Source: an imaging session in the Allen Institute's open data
# A small turn of the eye changes which V1 cells answer a picture, but matters less in higher areas

A head-fixed mouse watching the same photograph hundreds of times seems to offer its cortex the same input each time. In this animal it did not. Its eye jumped and drifted by small amounts, and as it shifted some cells in primary visual cortex (V1) dropped out of the response and others took their place. Picture-selective V1 cells responded five to eight times more strongly at their best eye position than at their worst. In the anteromedial area, recorded at the same moments, the difference was less than twofold.

The mouse was also a tireless runner. It covered about 960 metres in 75 minutes, and its few rests exposed a second control on the same cells, one that turned their responses down within seconds. Eye position helped to choose which cells answered, and the animal's state set how loudly. A third influence, the last few seconds of stimulation, weakened some cells and strengthened others.

## The circuit and the experiment

Signals from the retina pass through the thalamus to V1, whose upper layers feed a ring of higher visual areas. This session followed 679 excitatory neurons in V1 and three of those areas: lateromedial (LM), anterolateral (AL) and anteromedial (AM). Each area supplied 137 to 211 cells, from two depths between 145 and 271 micrometres, mostly within layer 2/3. The cells made GCaMP6f, a protein that brightens when firing lets calcium in, and were imaged about 11 times a second. The signal favours bursts and misses many single spikes.

The mouse, a five-month-old male, had been trained to lick when a repeating picture changed. On this day it only watched and received no reward. It had seen these eight photographs in just one earlier session. Each flash lasted a quarter of a second and was followed by half a second of grey. A picture typically repeated 12 times before another replaced it. The hour held 356 such changes and 190 omitted flashes, with five minutes of plain grey before and after, and a closing film not described here. The mouse ran during 86% of flashes, at a median of 26 cm/s.

All numbers below come from this one session. Other work is named as such, and the mechanisms are interpretations.

## Each picture has its own few cells

As is usual in upper-layer cortex, activity was sparse. Some 40 to 60 cells, under a tenth of the population, produced half of all the activity in distinct calcium bursts. A clear preference among the photographs, with at least 2% extra brightening for the favourite, appeared in 312 cells (46%). I call these picture cells.

Measured above the response to a middling picture, their second-best picture typically drove only 24% as much as the best. That figure hardly differed among the four areas (22 to 26%). Such narrow tuning may arise because strong inhibition lets a cell fire only when its inputs match the picture well, and the indicator probably sharpens it. Together the cells were very informative: while the mouse ran, their response to a single flash identified the picture 99% of the time.

## Sensitivity to eye position falls from V1 to AM

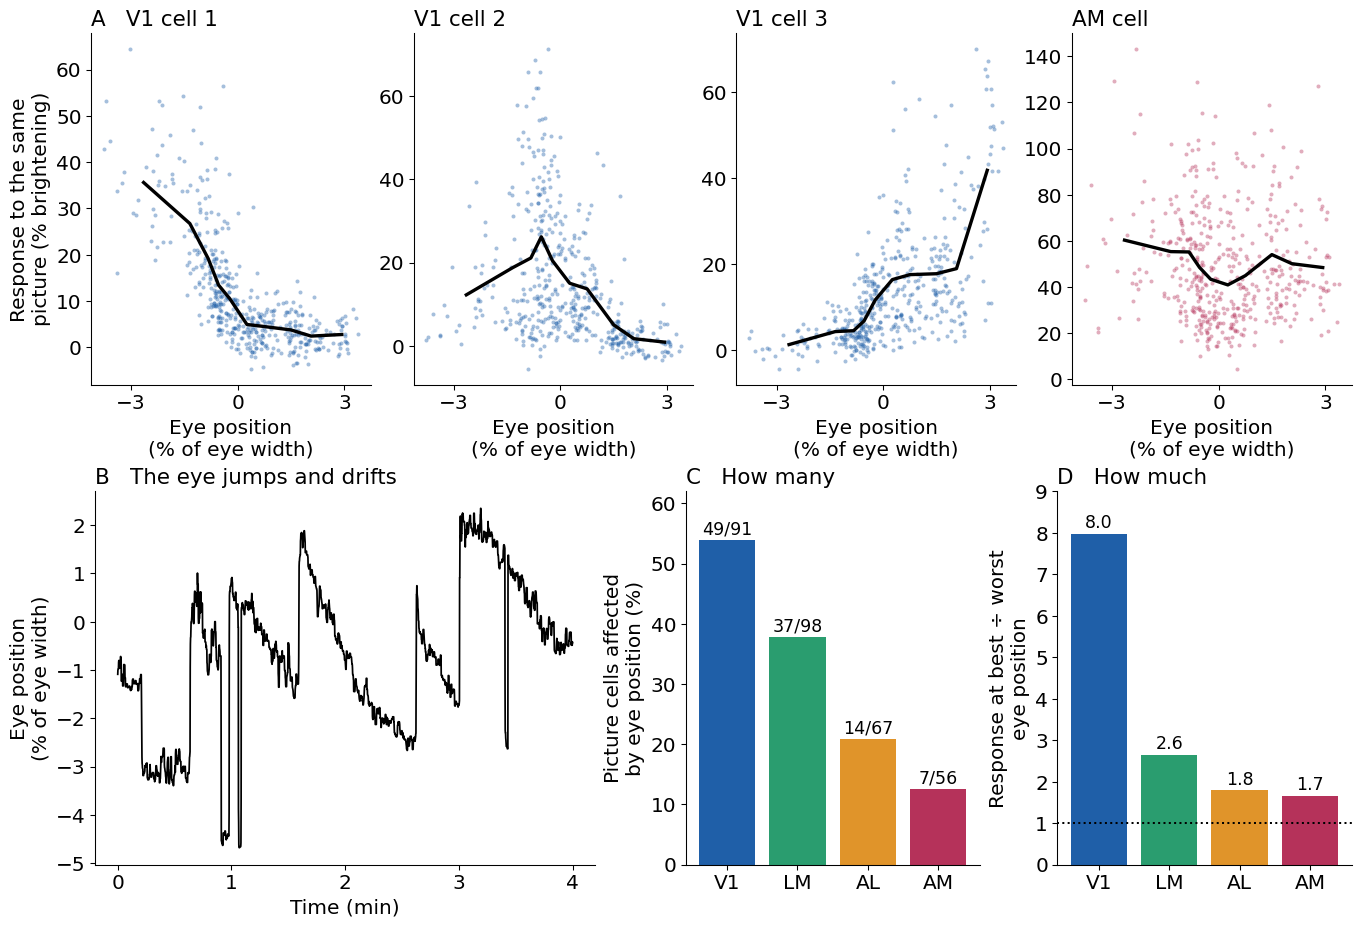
The eye made roughly 160 quick jumps during the hour and drifted between them (panel B). The movements were small. For nine tenths of the running time, the pupil's side-to-side position stayed within about 4% of the eye's width.

Panel A shows four cells that all preferred the same photograph, with one dot per flash. The first V1 cell responded when the eye lay to one side, the second when it lay near the middle, and the third when it lay to the other side. The AM cell responded wherever the eye pointed.

These cells are clear examples of a general gradient. After allowing for speed, pupil size and time in the session, eye position affected 54% of picture cells in V1, 38% in LM, 21% in AL and 13% in AM (panel C). Responses at a cell's best eye position exceeded those at its worst by a factor of 8.0 in V1, 2.6 in LM, 1.8 in AL and 1.7 in AM, measured on flashes that played no part in choosing those positions (panel D). Counting only distinct bursts, the factor was 4.6 in V1 and 1.4 in AM.

During running, eye position predicted 11% of the flash-to-flash variance of the average V1 picture cell. Speed and pupil size each predicted 2% or less. In AM, eye position predicted 1% at most. Across all areas, the pattern of responding cells carried enough detail to track where the eye was pointing, with a correlation of 0.73.

Slow drift of the recording cannot account for this, because the pattern changed within seconds when the eye moved. For flashes of the same picture 1.5 to 3 seconds apart, the cells' departures from their usual responses correlated at 0.33 if the eye had stayed put and at less than 0.2 if it had jumped. Nor were the higher areas simply harder to measure. Their responses were as large as those in V1, and among the strongest third of cells the affected share still fell from 71% in V1 to 25% in AM. Eye position also predicted essentially nothing when a cell's non-preferred pictures were on the screen, which argues against movement of the tissue. In 25 affected V1 cells that answered two pictures, the eye position favoured for one was unrelated to that for the other. This points to a shift of the retinal image rather than a general boost at certain gaze angles.

The likely mechanism lies in receptive fields, the patches of the visual scene to which cells respond. A small turn of the eye can slide an edge into or out of a small V1 field. Other work shows that fields grow larger up the mouse's visual hierarchy (D'Souza and colleagues, Nature Communications, 2022). A cell that pools many V1 inputs could keep its drive while the individual inputs exchange places. Here the higher areas gained that tolerance while staying just as selective among the pictures. Receptive fields were not mapped in this session, however, and each area was sampled at one site, which may have faced a finer or coarser part of the photographs.

## Cells with the same preference mostly fluctuate alone

Cells that favour one picture might be expected to form a tight team, strong together on some flashes and weak together on others. They barely did. During running, their fluctuations correlated at only 0.03 on average, whether the two cells lay in the same area or in different ones.

In V1 that average concealed opposing groups. Pairs that favoured similar eye positions correlated at +0.11, and pairs that favoured opposite positions at −0.09. Such pairs could be mistaken for cells that excite or inhibit one another, although a shared shift of the retinal image is enough to explain them.

Single cells also ran in streaks. With leftover calcium discounted, a cell's response to one flash correlated with its response to the next at about 0.3, or half that for distinct bursts alone. After allowing for eye position, running, pupil and time, the overall correlation was still about 0.2, and it took about seven seconds to die away. Streaks weakened but survived across an omitted flash, by which time the calcium signal had fallen to about 6% of its peak.

Most variability therefore remains unexplained: all the measured factors together predicted only about 6% of it in the average picture cell, and measurement noise adds roughly another tenth. My guess is that slow changes in each cell's excitability, or in the inhibition it receives, supply part of the rest.

## Responses sink at rest and surge as running begins

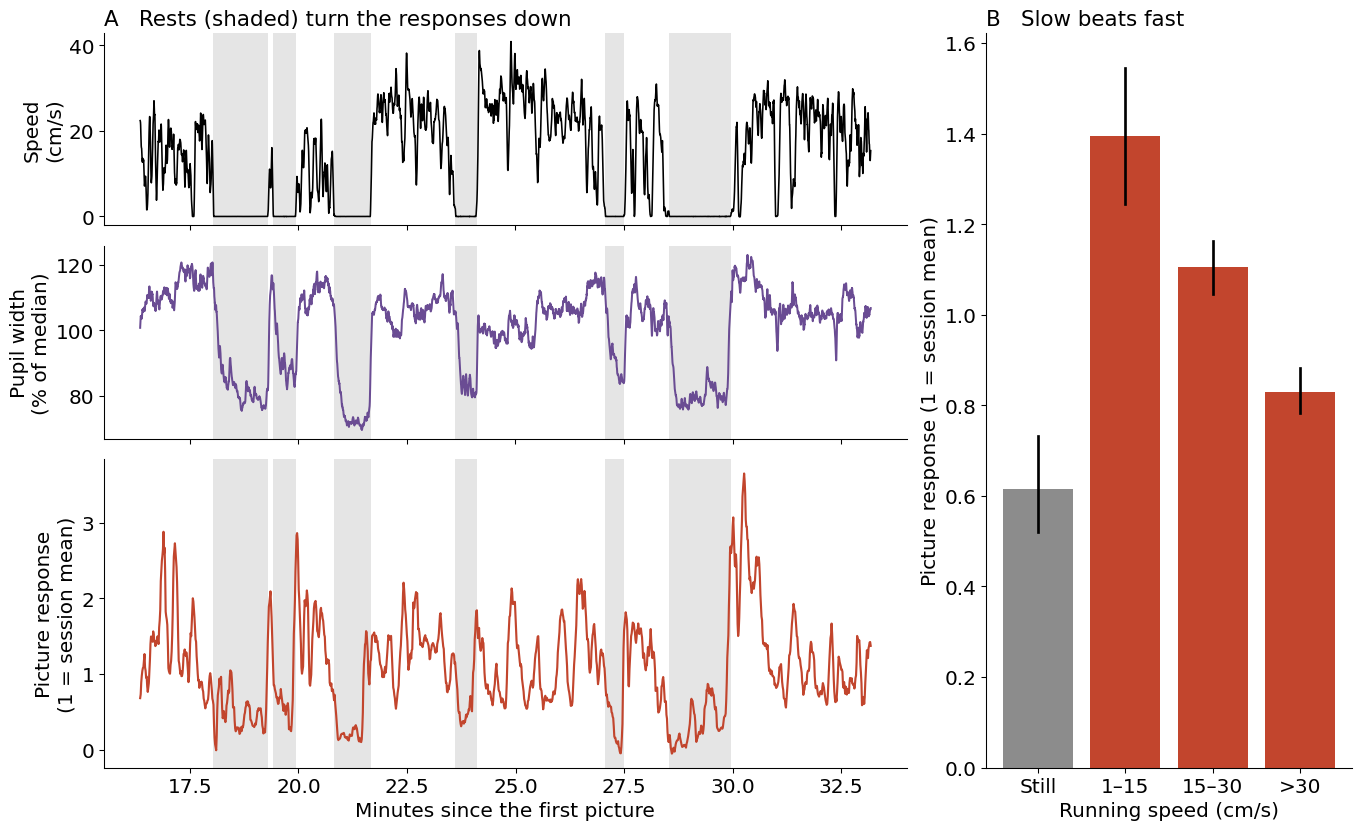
Between minutes 18 and 30 the mouse took six long rests, lasting 27 to 87 seconds. Picture responses at rest were 40% of those during running in the same part of the session. Four fifths of picture cells weakened, and nearly half lost more than three quarters of their response. The deeper V1 cells lost most, keeping 17%, while the upper LM cells kept 62%. A single flash now identified the picture only 77% of the time.

The loss held at matched eye positions. The cells' baseline brightness changed by only about 1%, so they had not slipped out of focus.

The cells changed faster than the pupil. About three seconds after a stop, responses had fallen to their resting level, while the pupil had narrowed by only 6% of an eventual 27%. Recovery could even precede running. In six of the seven rests longer than eight seconds, responses rose during the last 2.5 seconds before the wheel turned. Taking the session's average response as 1, they climbed from 0.6 late in the rest to 1.5 just before the start, and reached 2.4 in the first three seconds of movement.

More speed did not bring more response (panel B). Responses averaged 1.40 at 1 to 15 cm/s, 1.11 at 15 to 30 cm/s and 0.83 above that. Slow movement beat fast running in every ten-minute stretch of the hour, but speed itself may matter little. The fastest running came mostly late, when responses were generally lower, and slow movement went with a wider pupil and a different gaze. Allowing for all three left only a fifth to a third of the gap.

Running is known to raise visual responses in mice. One proposed route uses VIP interneurons, which inhibit other inhibitory cells and so release the excitatory ones. The timing here suggests that the cells follow an arousal signal that comes on as the animal prepares to move. My guess is that, for so habitual a runner, fast steady running is a less alert state than starting or hesitating. Small body movements before the wheel turned could also contribute, and seven rests are a thin sample.

## Repetition weakens some cells and strengthens others

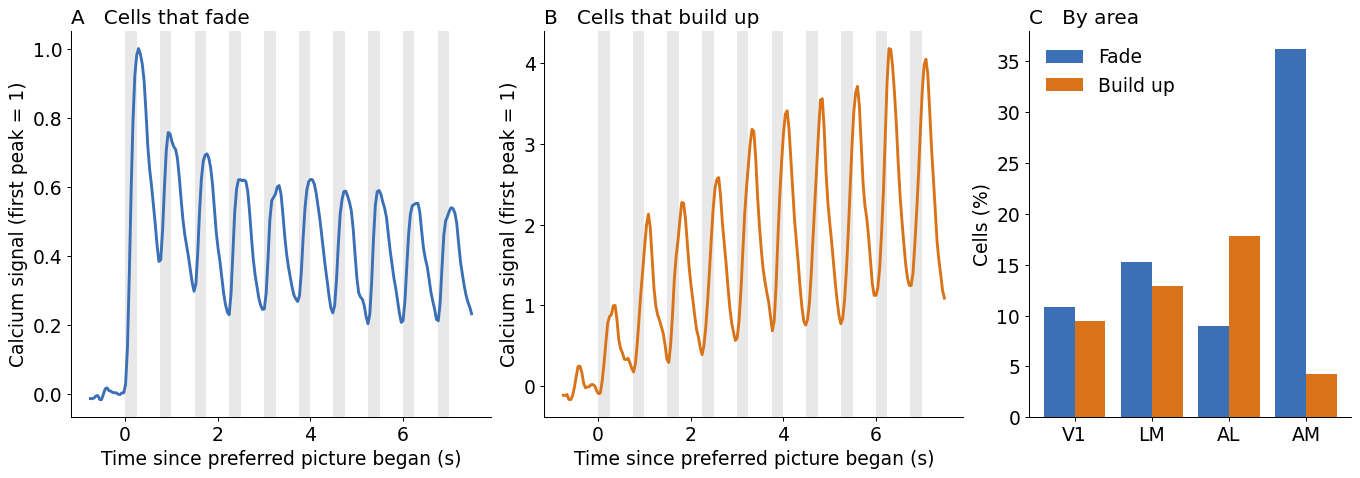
A new picture evoked about 1.5 times as much activity in distinct calcium bursts as its later repeats did. That is the standard result in this task, and it has been proposed as a short-term memory that lets mice detect changes (Hu and colleagues, PLoS Computational Biology, 2021). In the overall calcium signal the advantage was smaller, from almost nothing to 30% depending on how much of the surrounding tissue's glow is discounted. Beneath these averages, individual cells were moving in opposite directions.

Of 262 picture cells with a clear peak after each flash, 43 reliably faded and 30 reliably built up. Including cells that answered mainly the first flash raises the fading count to between 50 and 70. Fading was abrupt. The rise evoked by the second flash was already only 42% of the first, and it then settled near 38%. Building was gradual, reaching 1.7 times the first response on the second flash and 2.5 times on the sixth to tenth. The peaks in the figure stand higher than this because each rides on calcium left from the last. The tendency was a fairly stable trait of the cell, with a correlation of about 0.6 between separate sets of presentations.

AM stood apart, with 17 fading cells and only two builders. V1, LM and AL together had 26 and 28. The area least affected by eye position was thus the one most inclined to emphasise a new picture.

One omitted flash partly reset both kinds of cell. Fading cells recovered from 38% to 56% of their first response, and builders slipped from 2.5 to about 1.5 times theirs. The memory involved therefore decays over seconds.

Depressing synapses or fast inhibition could produce the fading, and a gradual release from inhibition could produce the growth. In other work on V1, pyramidal cells likewise divided into depressing and sensitising kinds, according to the balance of their input from parvalbumin and somatostatin interneurons (Heintz and colleagues, Nature Communications, 2022). The number of builders here is uncertain, ranging from 23 to 59 with the measure of activity. The indicator may also exaggerate their growth, since it responds more steeply on top of leftover calcium.

## A few suppressed cells fill the gap left by a missing picture

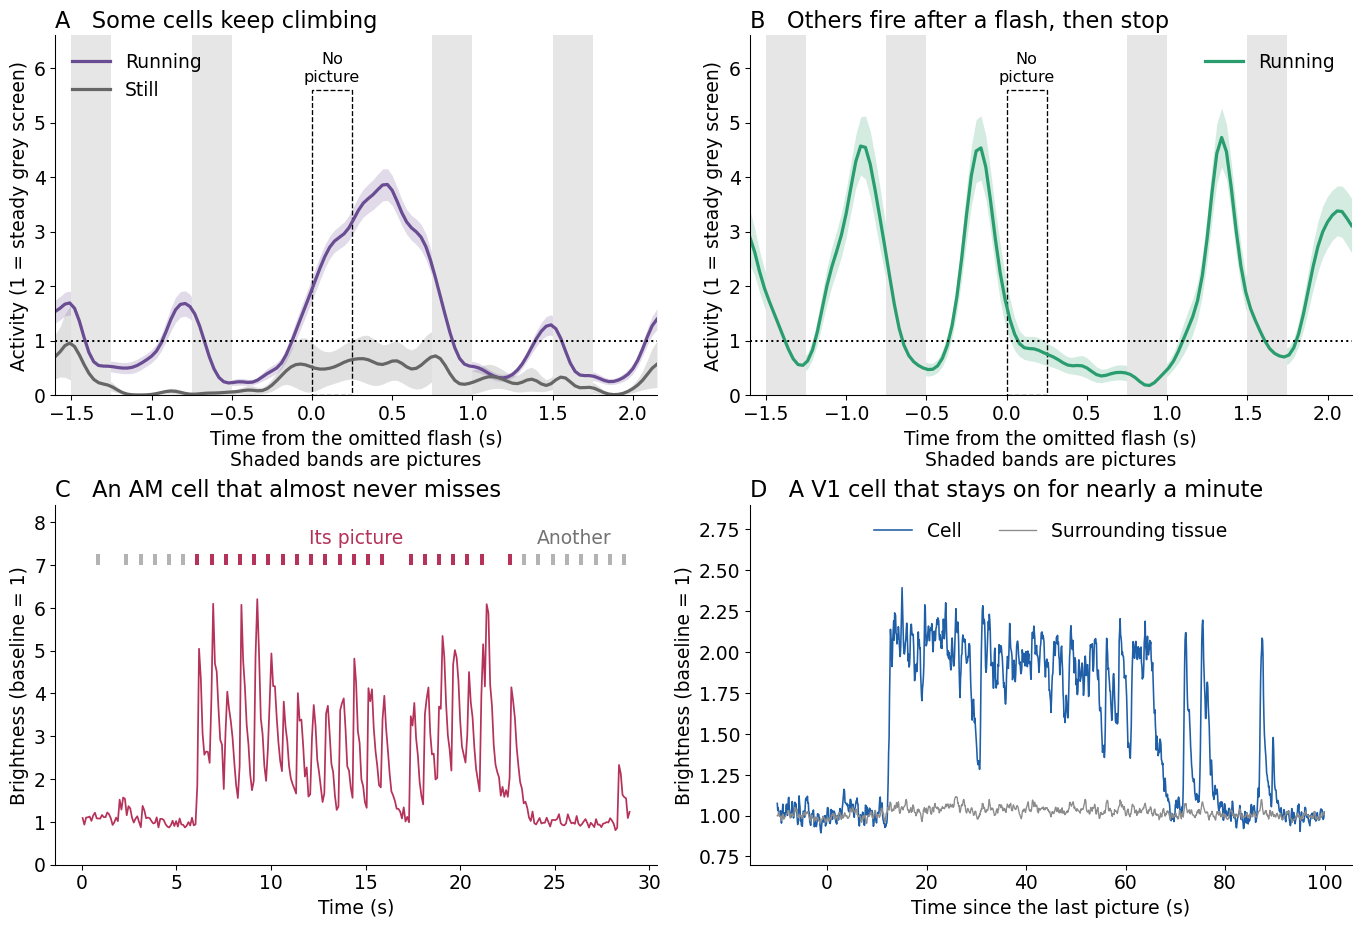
Seventy-seven cells (11%) worked against the rhythm of the screen, being less than half as active during flashes as in the pauses. They made up 7% of V1 cells, 11% of LM and AL cells, and 19% of AM cells. About half also count as picture cells. Omitted flashes revealed two kinds among them, with the remainder falling between.

About a quarter, some 3% of all cells, were climbers (panel A). During running, each flash pushed their activity down to a quarter of its level on a steady grey screen. They regained and passed that level before the next flash was due. If it failed to come, they kept climbing, averaged about three times the grey level, and peaked 0.45 seconds after the missing onset. The next picture shut them down again. During the 19 omissions that fell at rest, they were only a fifth as active.

Another third fired briefly about 0.35 seconds after a picture vanished, usually favouring particular pictures, and then fell quiet even if no flash followed (panel B). These look like delayed responses to the picture's disappearance.

The climbers' activity could be read as a signal of violated expectation. But the climb began before anything unexpected had happened, and continued smoothly through the moment of omission. The simpler account is that pictures inhibit these cells and that they rebound, with an overshoot, when the inhibition lifts. Because the rhythm never varied, a learned sense of timing cannot be excluded.

In other mice, VIP interneurons ramp in much this way between familiar pictures, but far less between novel ones, and such ramps are rare in excitatory cells (Garrett and colleagues, eLife, 2020). Here a few excitatory cells in every area ramped in only the second session with these pictures. Whether VIP cells release them is a guess.

The mouse itself slowed by about 3 cm/s around omissions and not at all after picture changes. About half of that slowing was present too early to be a reaction, so it is weak evidence that the animal noticed. The climbers became active whether it slowed or sped up.

## A few extraordinary cells

One upper AM cell was an almost perfect detector (panel C). It at least doubled its brightness on 580 of the 587 flashes of its picture, and on only 16 of 3,710 repeats of the others. It typically brightened fivefold, and still about fourfold at rest. This cell and one neighbour produced two thirds of all the burst activity among the 46 cells imaged at that depth. Such reliability probably requires input far above threshold, so that changes in gaze and arousal rarely silence the cell. It also means that the average signal of an imaged sample can be largely the voice of two neurons.

Five V1 cells, four of them at the deeper level, did something quite different. Each was quiet for at least 95% of the session but had one episode of sustained high calcium lasting 20 to 67 seconds. Two of these episodes were already under way when recording began. The cell in panel D switched on about 13 seconds after the last picture, stayed near twice its usual brightness for 55 seconds in front of a blank screen, and then returned to baseline.

The surrounding tissue barely changed, so this was neither a shift of focus nor a discharge of the whole local network. Persistent firing sustained by the cell's own membrane currents is one possibility. A temporary failure to clear calcium is another, and the recording cannot tell them apart.

